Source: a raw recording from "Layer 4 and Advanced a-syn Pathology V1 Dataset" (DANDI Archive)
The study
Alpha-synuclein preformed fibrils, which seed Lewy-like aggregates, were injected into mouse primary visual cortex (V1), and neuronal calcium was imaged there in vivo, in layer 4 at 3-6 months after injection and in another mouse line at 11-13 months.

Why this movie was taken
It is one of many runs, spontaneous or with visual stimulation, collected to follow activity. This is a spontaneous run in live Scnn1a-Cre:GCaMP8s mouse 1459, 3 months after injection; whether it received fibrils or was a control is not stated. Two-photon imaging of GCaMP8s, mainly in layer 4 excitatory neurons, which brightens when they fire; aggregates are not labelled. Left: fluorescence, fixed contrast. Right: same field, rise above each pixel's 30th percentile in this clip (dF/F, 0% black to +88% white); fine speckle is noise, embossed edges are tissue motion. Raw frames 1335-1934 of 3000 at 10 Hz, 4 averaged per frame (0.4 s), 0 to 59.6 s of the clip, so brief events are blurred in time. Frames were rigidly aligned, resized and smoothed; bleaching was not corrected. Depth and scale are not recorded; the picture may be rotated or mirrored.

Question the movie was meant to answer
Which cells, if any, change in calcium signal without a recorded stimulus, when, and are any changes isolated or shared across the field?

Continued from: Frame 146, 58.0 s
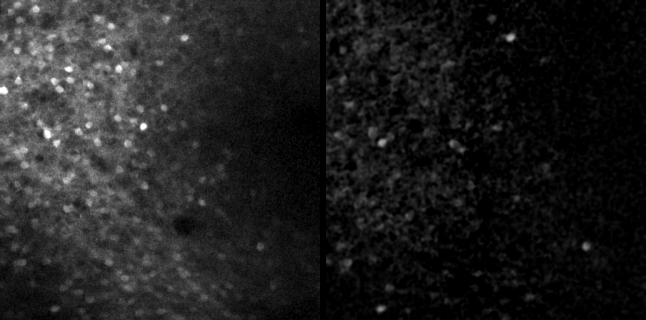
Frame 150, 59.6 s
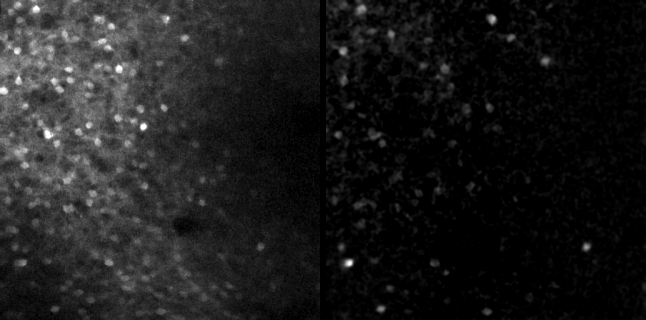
Layer 4 ends the clip by handing activity to a new scattered set of neurons as the shared rise drains away. The dense-region soma weakens steadily to faint by 59.6 s, and the upper border neuron dims too, as expected when firing slows and calcium is cleared. The dim-zone neuron peaks at 58.4 s and then declines only partly. A lower-edge neuron builds from 58.4 s to the ceiling at 59.6 s, probably through repeated spiking. A top-edge neuron strengthens alongside it, the upper-corner soma fires up again, and a neuron in the upper dim zone follows from 59.2 s.

Neuropil falls first in the upper tissue but lingers in the middle, where several somata flare briefly at 58.8 s. It is low over most of the tissue by 59.6 s. The dim zone stays near its usual level and somata stay sharp, so waning shared input is more likely than an optical change, though the small, weakly raised somata left behind are uncertain.

Across this minute about two thirds of the detectable somata rise at least once, but typically only about one in twenty is raised at any moment. Spontaneous firing is mainly sparse and cell-specific, with occasional local co-activation within weak shared rises that motion and field-wide light changes partly confound.

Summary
Layer 4 excitatory neurons in V1 turn thalamic and recurrent cortical input into spikes. Each spike admits calcium, GCaMP8s brightens, and clearance then dims it. Without a recorded stimulus, a sparse, changing set of neurons carried the activity: about two thirds of 190 detectable somata rose at least once, but typically only one in twenty at any moment. One strong cell at 0 s faded within 2-3 s and fired again at 39.2 s, while another stayed raised from about 1.2 s until 15.2 s, probably through repeated spiking. Tissue motion, probably animal movement, ran from 18.4 to about 23.6 s. During its largest displacement, three widely separated neurons reached the display ceiling within one 0.4 s step at 21.2 s, then faded separately. Dense-region neighbours co-activated at 36.8-38.4 s and again at about 49-54 s, outlasting the surrounding neuropil rise both times; common input plus recurrent excitation is plausible. Between these episodes, corner, top-edge and dim-zone neurons took over. The apparent lulls at 16.8-17.2, 41.2-41.6 and 56.0-56.8 s were probably partly field-wide losses of light. The clip ended with a few separate neurons active at 59.6 s.

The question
Partly answered. Individual neurons clearly change without a recorded stimulus, mostly on their own schedules. Some changes are shared: a scattered set at 21.2 s, and the dense-region cluster at 37.2-38.4 and 51.6-52.8 s, where sharp somata stand out from dark neuropil. Across the clip, pairwise correlation is weak but above shuffled data, slightly higher for near neighbours (mean 0.05) than for distant cells (0.03). Neuropil rises at 15.2 and 37.2 s are strongest in labelled tissue; those at 28.4-32.4 s are at least as strong in the dim zone, so they may not be neural. Motion at 18.4-23.6, 36.4-38.0 and 50.4-51.2 s and field-wide light changes prevent a firm measure of synchrony. Focus stayed steady through the lulls. Spike counts, dim-zone silence and any fibril effect remain unresolved.

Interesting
1. Dense-region neighbours can step up within one 0.4 s frame and then stop over one to three seconds (37.2-39.6, 51.6-55.2 s), though at 32.0-33.2 and 49.2-51.6 s their onsets were staggered. Shared input may supply the common step while intrinsic excitability or private input sets duration. Confidence is moderate for the pattern, low for the cause, because both steps fall near tissue motion. Test whether onset correlations exceed offset correlations and shuffled data across all 3000 frames; then stimulate single cells optogenetically and record their neighbours.

2. Some neurons stay raised far longer than GCaMP8s decays after brief firing (1.2-15.2 s; a corner neuron near the ceiling from 44.8 to 51.6 s). They may spike persistently, or handle calcium abnormally. Confidence is high in the sustained signal, low in mechanism. Use faster imaging with cell-attached recording, and compare identified fibril and control mice with later aggregate staining.

3. Scattered neurons switched on together at 21.2 s during the largest tissue displacement. Movement or arousal may recruit a few responsive cells; in mouse V1, running modulates only some excitatory neurons (PMC5030095). Confidence is low from one event. Record running and pupil, and add a calcium-independent structural marker, which would also show how much of the field-wide dimming is light and how much is quieter neuropil.

